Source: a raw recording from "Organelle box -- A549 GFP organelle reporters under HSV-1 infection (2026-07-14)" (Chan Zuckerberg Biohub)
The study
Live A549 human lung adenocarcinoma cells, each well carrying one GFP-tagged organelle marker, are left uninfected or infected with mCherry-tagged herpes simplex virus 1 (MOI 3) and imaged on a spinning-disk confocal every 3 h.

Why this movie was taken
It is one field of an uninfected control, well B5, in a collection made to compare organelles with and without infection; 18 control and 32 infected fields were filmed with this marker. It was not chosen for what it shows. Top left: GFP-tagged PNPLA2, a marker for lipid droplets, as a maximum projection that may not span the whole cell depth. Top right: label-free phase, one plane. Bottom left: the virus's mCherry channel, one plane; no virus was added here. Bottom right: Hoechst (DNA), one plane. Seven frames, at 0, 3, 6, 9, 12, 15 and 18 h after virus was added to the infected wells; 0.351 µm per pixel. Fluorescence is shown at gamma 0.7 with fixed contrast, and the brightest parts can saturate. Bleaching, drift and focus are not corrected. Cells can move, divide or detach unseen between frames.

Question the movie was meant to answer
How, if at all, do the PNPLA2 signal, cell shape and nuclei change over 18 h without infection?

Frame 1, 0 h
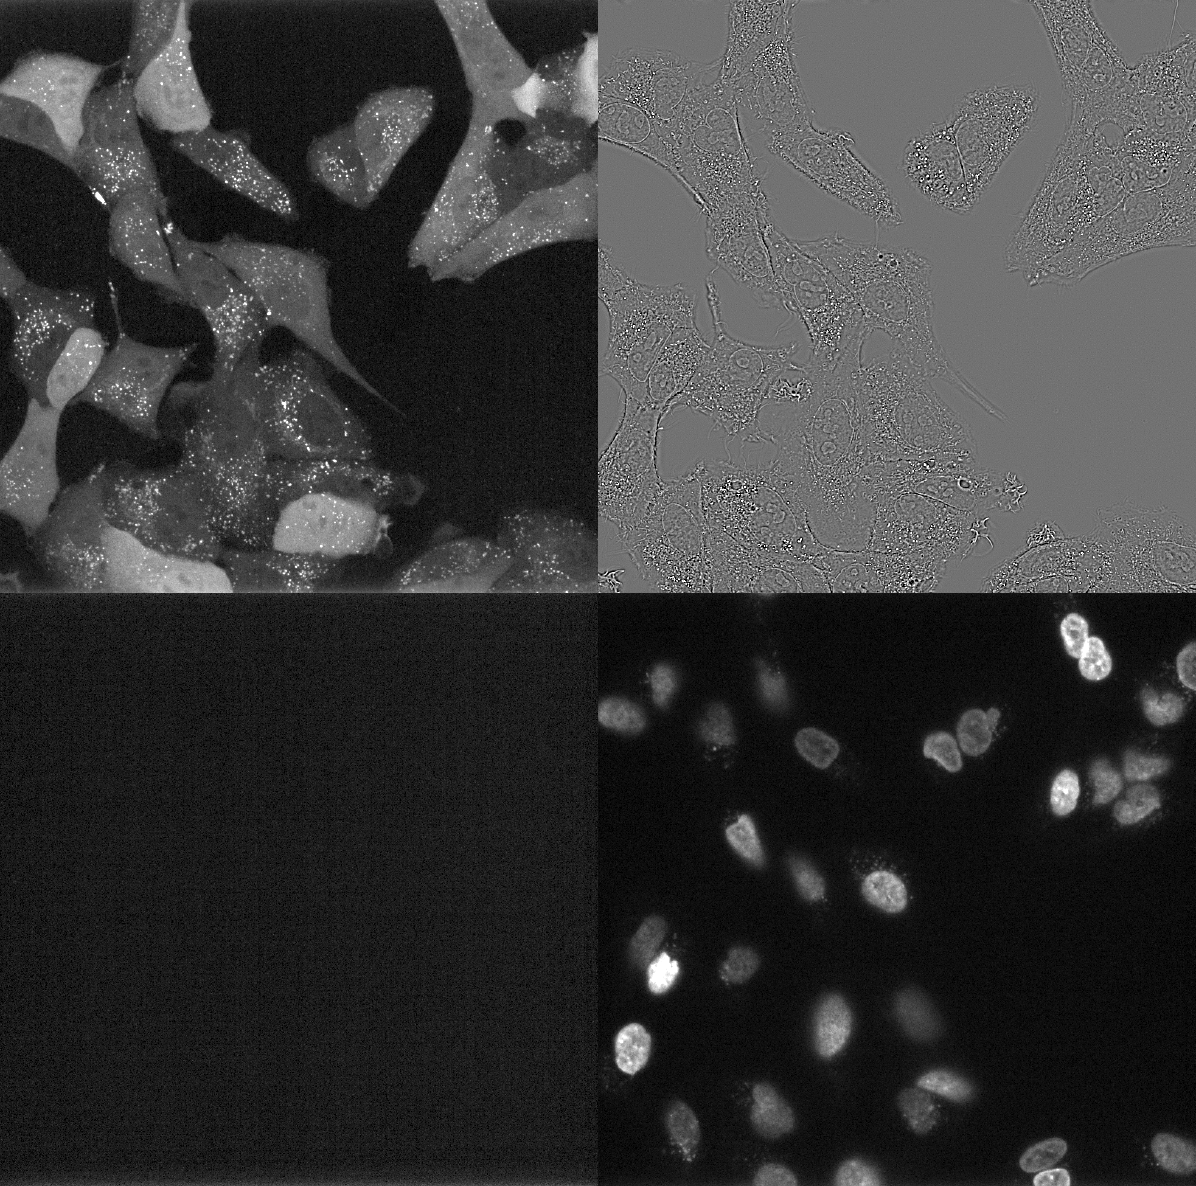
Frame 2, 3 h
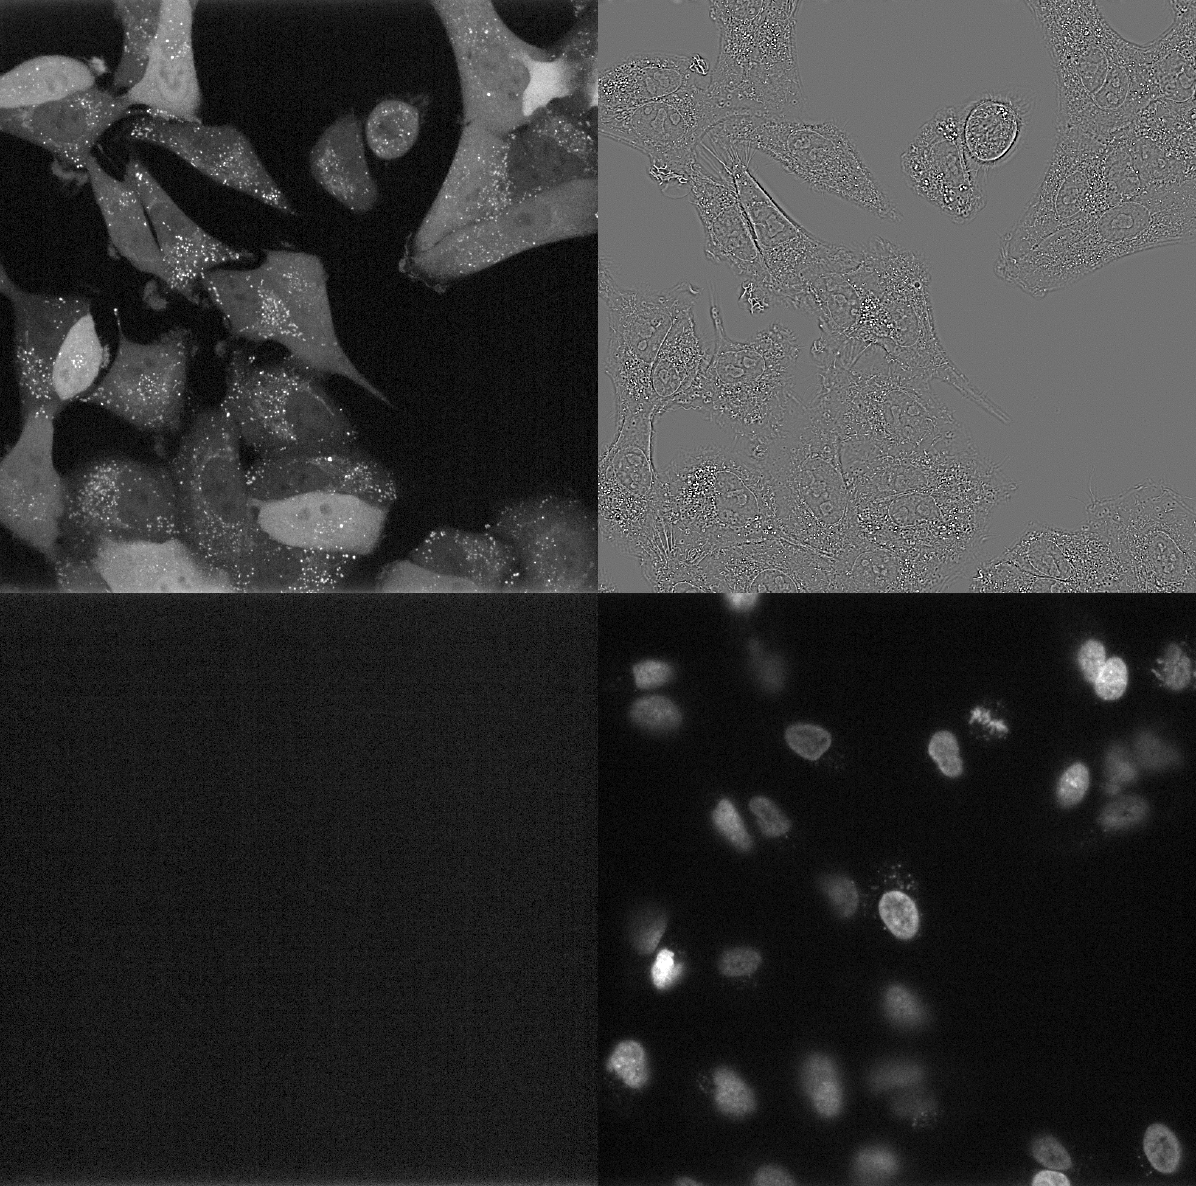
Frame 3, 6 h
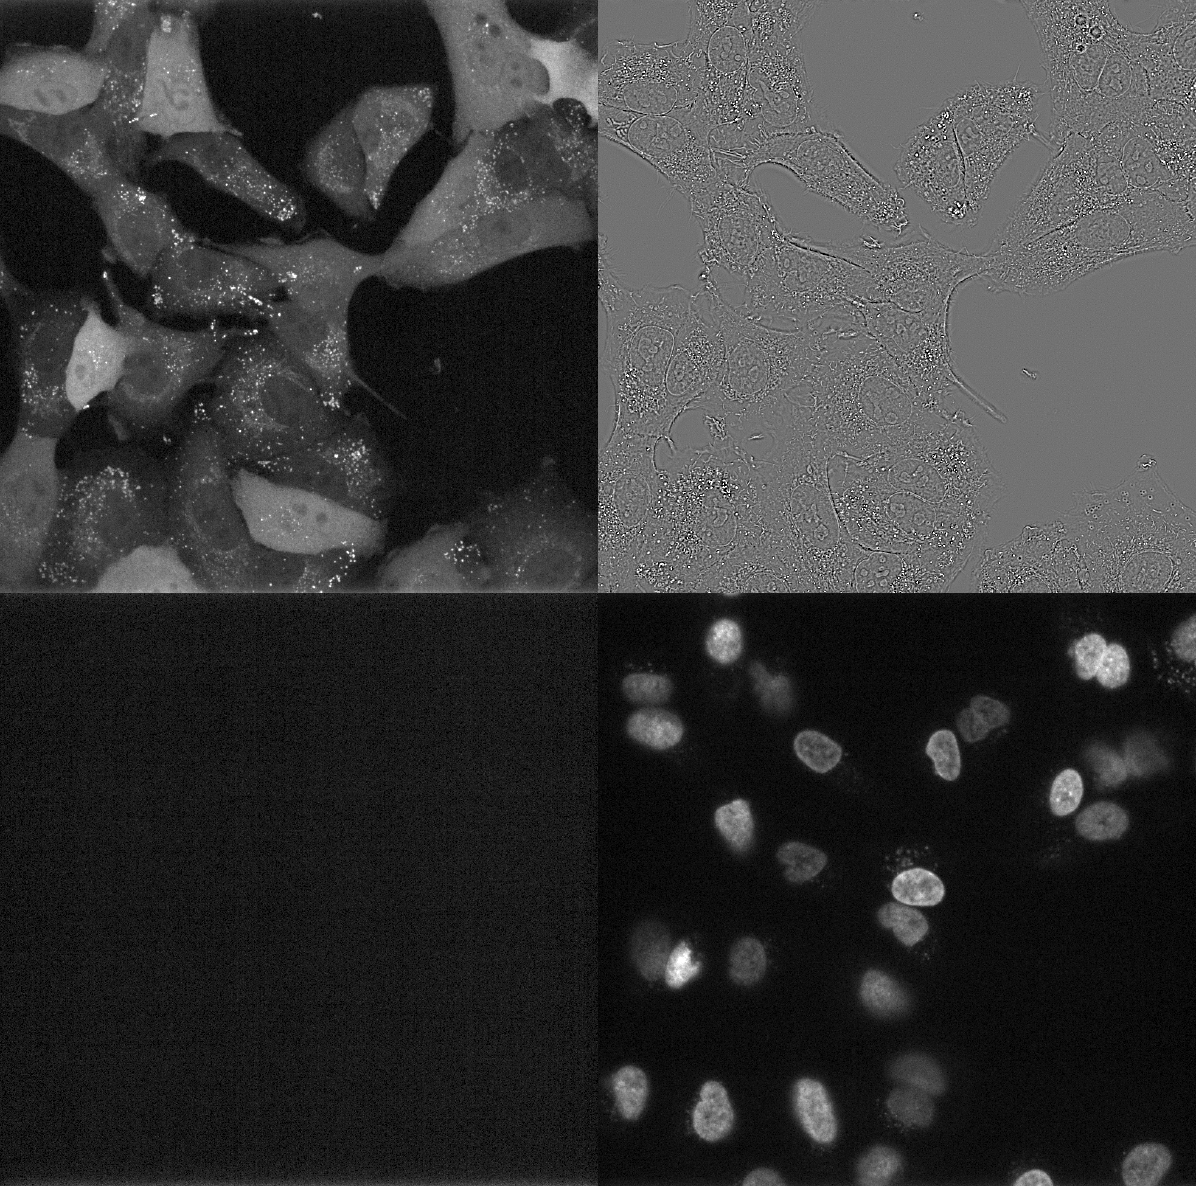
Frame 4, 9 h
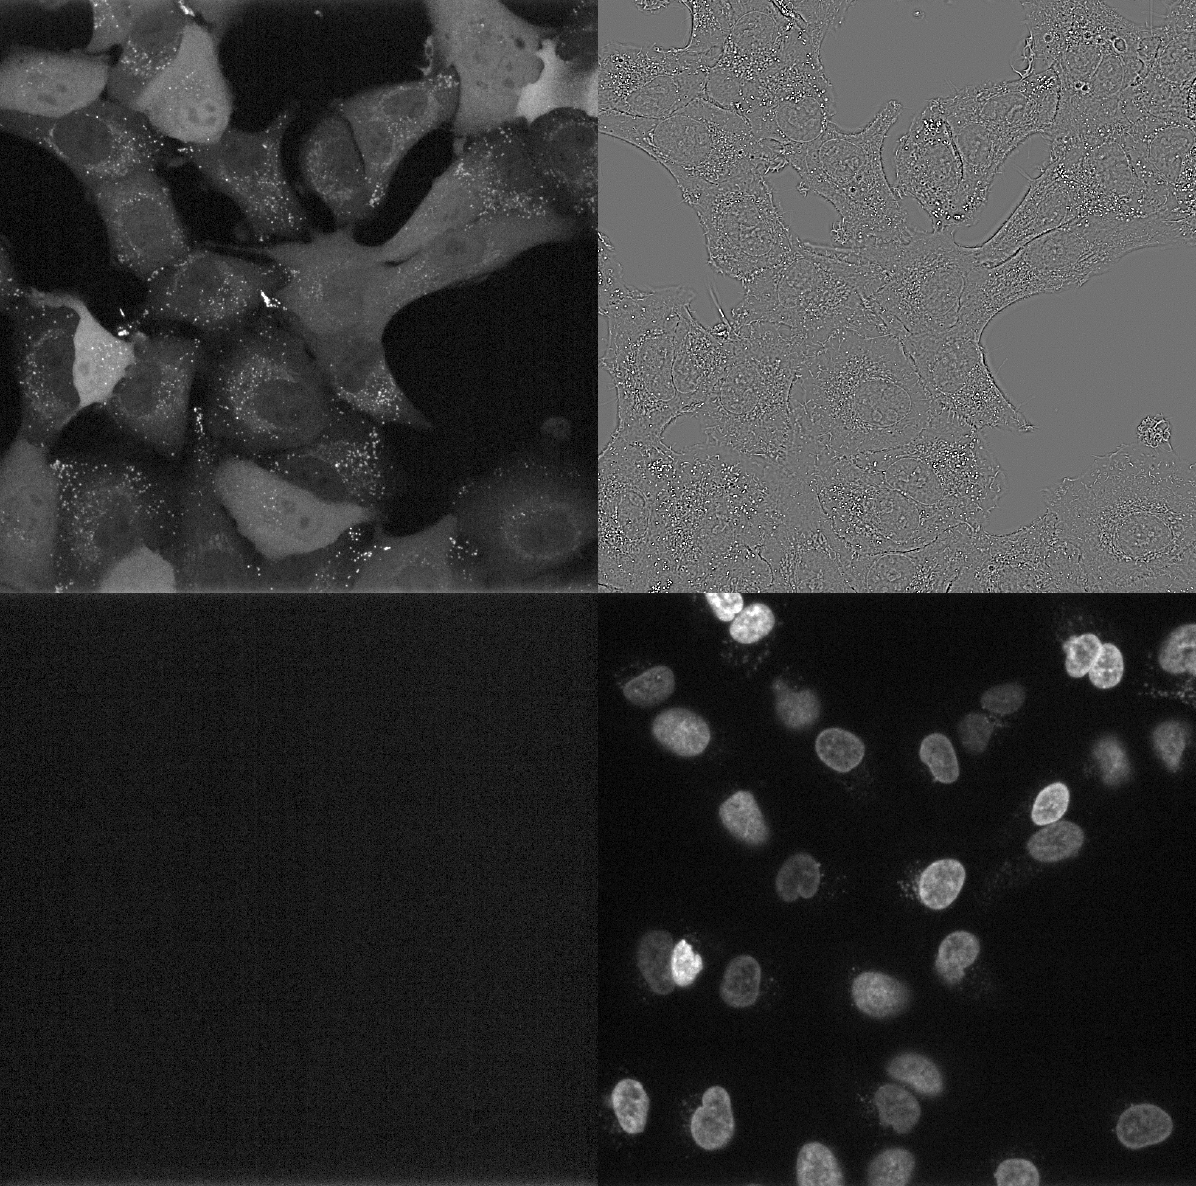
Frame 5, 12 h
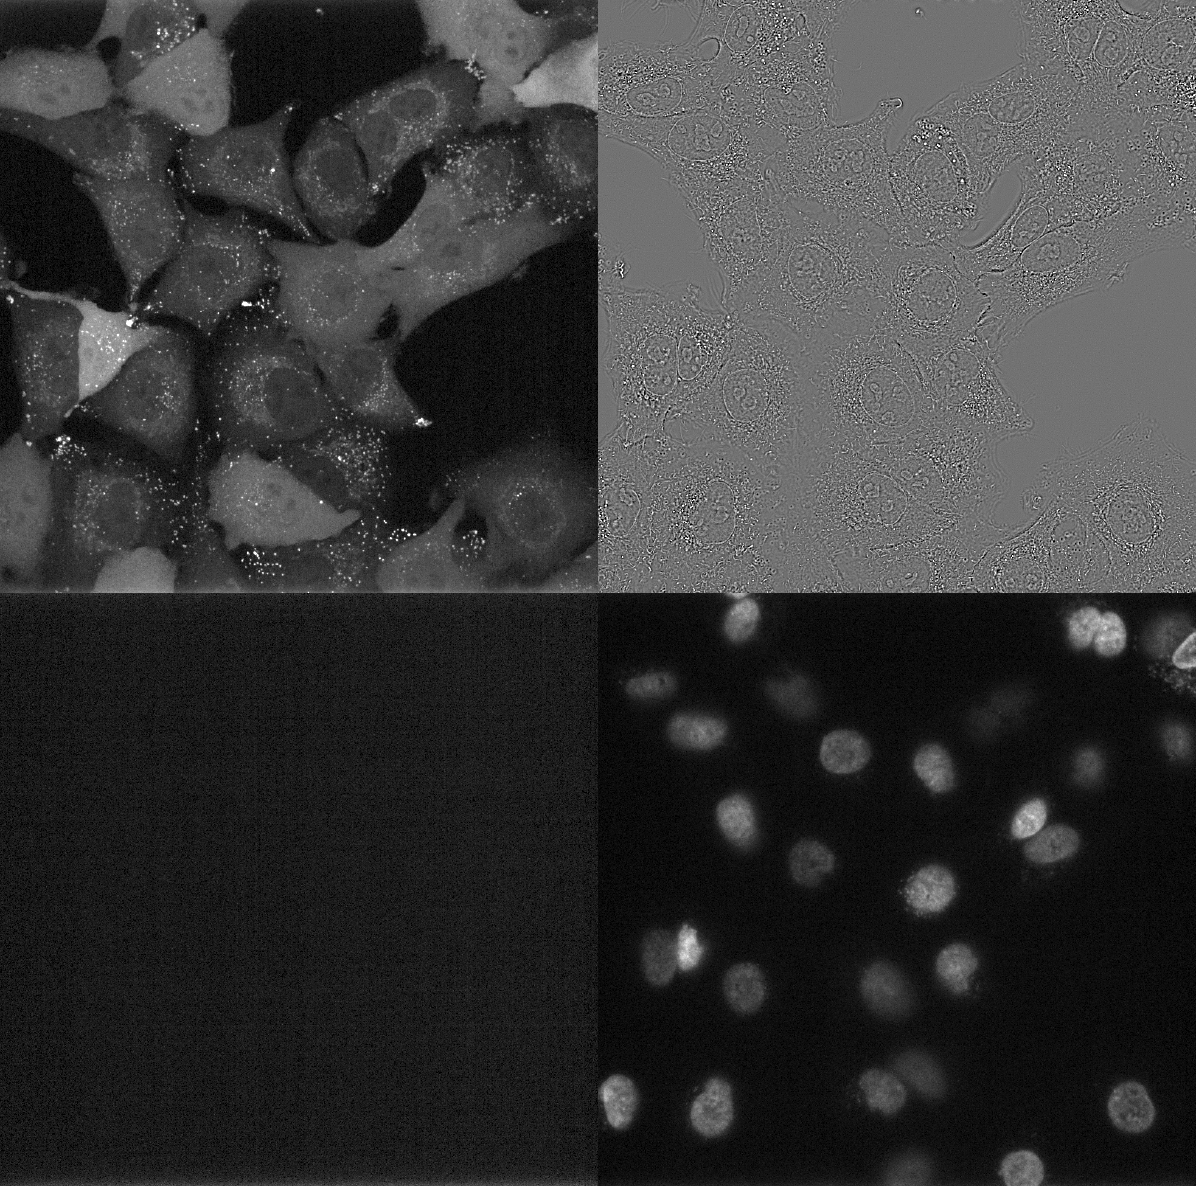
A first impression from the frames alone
A cell with a lobed nucleus divides its chromosomes but seems not to divide its cytoplasm. Frames: the lobed nucleus at 0 h is replaced by a ragged chromosome bar in a rounded cell at 3 h. At 6 h there are two overlapping nuclei in a respread body, and from 9 to 18 h two nuclei or nuclear shadows sit in one continuous PNPLA2-positive body without a clear border. Inference: failed or regressed cytokinesis, perhaps linked to the earlier lobe through lagging chromatin or extra centrosomes. If spontaneous binucleation is common in this line, infected wells must not count such cells as virus-induced fusion.

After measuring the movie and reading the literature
One uninfected cell divides its nucleus, not itself
In an uninfected lung cancer cell culture, one cell went through mitosis and appears to have become a single cell with two nuclei, an ordinary kind of division failure; nothing here ties it to the odd nuclear shape the cell had beforehand.

The limits come first. This is one cell. There is no membrane label, the key minutes of division fell between frames, and border tests lose power once cells crowd.

Within those limits the first reader saw correctly. In an open patch of an uninfected field, the right-hand cell of a pair has one nucleus with a side lobe at 0 h and a ragged chromosome bar in a rounded body at 3 h. By 6 h it has flattened and holds two overlapping nuclei, which stay side by side to 18 h. Its neighbour does not divide, so identity is clear.

Is it one cell? At 6 and 9 h phase shows no line between the nuclei. The seam score is 6.9 and 6.6, inside the range for strips over single nuclei in the same time points (95th percentile 8.4, n = 49 and 46). The border with the neighbour scores 20.2 and 18.7 in the same frames, and a separated sister pair elsewhere scores 12.3 at 9 h. Later seam results should not be leaned on: one truly separated pair looks seamless at 15-18 h, and the neighbour border fades too. In the late frames the evidence is anatomical and judged by eye: two outlined nuclei with nucleoli, touching, inside one perinuclear PNPLA2 ring. I put failed or early regressed cytokinesis at about 90%. Maximum projection could hide a slanted border, but could not create the mitosis or the second nucleus.

The proposed cause fares worse. Two other lobed or notched nuclei were followed through mitosis and both gave separate daughters, one in this movie and one in field_B_5_6 despite strands between its anaphase plates. Three further followed divisions also separated (field_A_5_3 at 15 h, field_B_5_6 at 3 h and 15 h). So 1 of 6 clearly followed divisions ended binucleate, but that case was selected and this is no rate. Centrosomes and lagging chromatin in the case are untested.

No second full sequence was found in 3 other controls. Two cells in field_A_5_0 nevertheless look bi- or multinucleate early in filming. A two-nucleus cell in an infected well therefore need not mean virus-induced fusion; how often that matters was not counted.

The record reports nothing on this and has no paper. Spontaneous cytokinesis failure is established: 0.92% and 7.19% of divisions in untreated HBEC and MeT5A cells (PMC5355243). What is left is one more example, in A549.

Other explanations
1. Two daughters with an unseen thin or slanted border, about 7%. For: seam tests miss some real borders late; sisters share GFP level. Against: no seam at 6-9 h; one ring around both nuclei.
2. Daughters joined by an open or late bridge, or refused: about 1-2%; hard to tell from early regression. Against: no neck at 6 h.
3. Cell fusion or an arriving second cell: under 1%. The pair was isolated at 0-6 h, the neighbour is still present and no virus was added.
4. One deeply folded nucleus: about 1%. Against: separate outlines with nucleoli, and two Hoechst bodies at 9 h.
Cause, spontaneous or from light or Hoechst damage: cannot be told. Five other divisions under the same imaging separated, and some two-nucleus cells existed early in field_A_5_0.
Image handling: the GFP maximum projection can merge overlapping cells and hide a slanted border, and single-plane phase can miss one out of plane. Neither creates the mitosis or the second nucleus, which appear in Hoechst and phase planes. Gamma and fixed contrast do not explain the result; there is no averaging over time.

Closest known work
Nearest: PMC5355243 (opened in part). Live imaging of bronchial epithelial HBEC and mesothelial MeT5A cells; binucleate cells arise by cytokinesis failure with bridge regression. In untreated mononucleated cells 0.92% (HBEC) and 7.19% (MeT5A) of divisions gave binucleate cells. Same: untreated human cells, mitosis to binucleate, filmed. Differs: not A549, finer timing, main subject asbestos. What is left as new: only that one such event is seen in A549 with a PNPLA2 reporter.
PMC6199859 (opened in part): A549 polynucleated giant cells under staurosporine; a significant fraction in treated but not untreated cultures. Same line, but drug-induced.
PMC9957731 (opened in part): time-lapse of polyploid giant cancer cells including karyokinesis without cytokinesis; ovarian cancer.
PMC5923373 (opened in part): review; nothing specific to A549 in the passages found.
PMC12217976, PMC8699595 (abstracts only): chromatin bridges and abandoned cytokinesis; a possible mechanism, untested here.
PMC10620154, PMC11468280 (opened, no matching passage): light and Hoechst toxicity.

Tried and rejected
GFP line-minimum and bottleneck tests: controls overlapped the case, so given no weight. Seam tests: given weight only at 6-9 h. Nuclear areas: not ploidy, since Hoechst is one plane and focus varies. Lobe as cause: unsupported, 2 of 3 lobed or notched nuclei divided fully. A failure rate: not estimated. Other mitotic candidates (and field_A_5_0 at 12 and 15 h, field_A_5_3 at 3 h) were left uncounted where daughters could not be followed with confidence.

